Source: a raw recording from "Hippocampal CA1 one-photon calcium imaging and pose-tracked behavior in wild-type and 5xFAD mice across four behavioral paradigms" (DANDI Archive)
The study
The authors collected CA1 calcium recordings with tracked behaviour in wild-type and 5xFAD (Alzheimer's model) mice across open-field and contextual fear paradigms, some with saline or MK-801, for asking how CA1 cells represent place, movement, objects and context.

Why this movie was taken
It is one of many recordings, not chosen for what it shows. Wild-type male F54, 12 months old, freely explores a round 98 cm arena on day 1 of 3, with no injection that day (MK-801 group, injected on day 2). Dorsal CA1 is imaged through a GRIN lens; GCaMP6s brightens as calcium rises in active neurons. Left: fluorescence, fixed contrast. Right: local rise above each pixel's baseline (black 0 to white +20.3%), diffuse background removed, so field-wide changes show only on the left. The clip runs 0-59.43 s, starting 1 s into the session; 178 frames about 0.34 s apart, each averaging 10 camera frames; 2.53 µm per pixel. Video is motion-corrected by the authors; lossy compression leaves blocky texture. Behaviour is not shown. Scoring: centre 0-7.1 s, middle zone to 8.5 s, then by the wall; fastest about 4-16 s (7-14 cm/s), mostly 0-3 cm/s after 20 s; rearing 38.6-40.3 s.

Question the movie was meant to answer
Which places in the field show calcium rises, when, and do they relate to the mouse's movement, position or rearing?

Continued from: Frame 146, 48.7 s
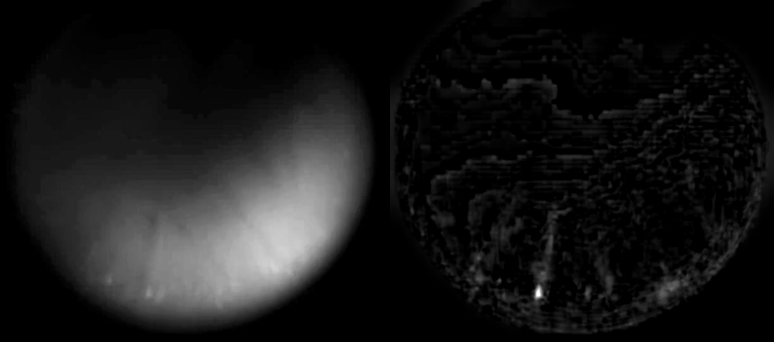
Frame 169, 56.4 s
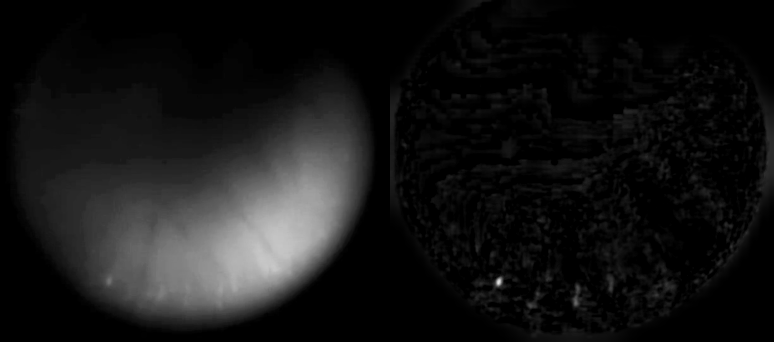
CA1 activity keeps moving between rim neurons, with no rear in this interval. The neuron near saturation at 48.7 s has weakened by 50.0 s, while an immediate neighbour on its rim side rises from about 49.3 s and outshines it. The first soma stays visible at the same place, so the second is a separate cell. Both fade together to traces by 55.1 s. The first cell's long inward streak largely goes by 50.0 s, making a dendrite less likely.

Toward the brightest tissue, another neuron jumps by 49.7 s, sags to about 51.7 s and climbs again to a second peak at 53.7 s, so it has probably fired at least twice. From about 53.4 s a second cell, some 30 µm inward, joins it, drawing the signal out into a long shape. This is the position active at 20, 30, 34 and 44 s. Both fall by 56.4 s. The broad column inward of them peaks with the somata, so dendrite or neuropil could contribute.

From 56.1 s, the outer cell of the former pair rises again in raw fluorescence too, to nearly 40% of its 26 s peak, now without its inner partner. The mouse is mostly slow by the wall, so fast running is probably not required, but place tuning remains untested.

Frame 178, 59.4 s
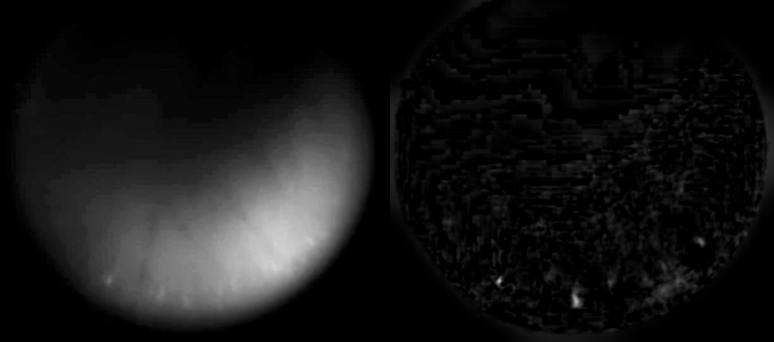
Several CA1 neurons become active again as the clip ends. A soma in the brightest tissue, absent at 56.4 s, is clear by 57.1 s and strongest near 57.4 s, at the position of the neuron that burst at 17 s. It dims by 58.4 s but still stands out in raw fluorescence at 59.4 s, as expected from a short spike burst read out by slowly clearing GCaMP6s. The rim neuron that peaked at 50 and 53.7 s climbs once more by 57.4 s, sags, and rises again in the last half-second, suggesting repeated spiking. The outer cell of the former pair, active since 56.1 s, stays high to about 58.4 s, then fades.

A diffuse patch along the outer edge of the brightest tissue rises from 57.1 s and softens after 58.4 s, so pooled neuropil, unresolved cells or a focus shift could contribute.

Across the minute, somatic transients occur during running, slow periods and around the rear. They are therefore not restricted to one behaviour, but a single path with one rear cannot separate position, speed and posture.

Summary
CA1 neurons, presumably mostly pyramidal, fire in bursts, calcium enters through voltage-gated channels, and GCaMP6s reports the load with slow decay. In this movie, discrete soma-sized rises moved among neurons near the lens rim, without a resolved wave or field-wide discharge. Several cells rose within the first seconds, in the arena centre. A strong burst built up from 6.0 to 7.4 s, during fast running, and then decayed smoothly for some 15 s; its flat look on the clipped display is not continued firing. Other cells joined along the wall at 9-14 s. As running ended, strong bursts followed in separate neurons at 17.1, 18.8 and 20.8 s. An adjacent pair rose together by 26 s; the inner cell fell to about 30% of its peak by 33.2 s, the outer to half, reaching a trace near 47 s. One cell rose during the rear (39.6 s), and other neurons, several of them active before, rose through to 59.4 s. The whole field also glowed about 30% brighter during running, for reasons the movie cannot resolve.

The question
Partly answered. The movie shows clearly where and when calcium rises: in compact sites along the rim and in the brightest tissue (10.1, 20.5, 29.9 and 59.4 s). Onsets were denser during fast running (20 compact onsets at 4-16 s, about 1.7 per second) than after 20 s (about 0.5 per second). They were also frequent in the first 4 s, at about 1 per second, when the mouse was mostly slow in the centre, so early-session novelty or position explains the trend as well as speed. The field-wide glow followed speed closely (r about 0.9 in 2 s steps, 0.8 without the slow trend), but this is one running epoch, and in three other wild-type mice the link was weaker (0.1-0.5). The glow changed even where no cells resolve, so focus or illumination may contribute. In other work, running raises hippocampal blood flow in rats (PMC7713412), and blood changes alone shifted cortical GFP by only about 1% at locomotion onset (PMC12119086), far less than here.

The cell that rose during the rear had also fired near 16 s without one, so it is not rearing-specific. Individual place or speed tuning remains untested: position, speed and time changed together along one path, with only one rear and no behaviour displayed. The dim upper field is uninformative, not demonstrably silent.

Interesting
1. Two neurons took about 8 s to lose half their signal (bursts of 6.0 and 26 s), against a median of about 3 s for 15 transients here. The declines were smooth and free of renewed rises, so slow clearance or indicator buffering of a large load is more likely than sustained firing. Similarly slow decays occur in the slowest tenth of transients in other mice of the dataset. Virally expressed GCaMP can itself cause slow, plateau-like waves in CA1 (PMC11265795); no such travelling sequence was found here. Spike inference on unsaturated traces would test for residual firing.

2. The adjacent pair rose together at 26 s, but the outer cell had fired alone near 19 s and did so again at 56 s. Shared input with separate control of firing is plausible, but one joint episode is weak evidence and light crosstalk is possible. Their later divergence needs only different decay rates. Demixed traces could be tested against shuffled correlations over the whole session.

3. Several positions are reused. One rim site fires near 20, 30, 34, 44 and 54 s, all by the wall at low speed. The site of the 17 s burst returns at about 40 and 57 s, and a site active in the centre at 1-3 s is matched within about 5 µm at 48.7 s by the wall. Reuse fits repeated place or state coding, or cells with little spatial selectivity; confidence is good for location, low for function. Cell registration and occupancy-normalised maps over repeated visits would test it.

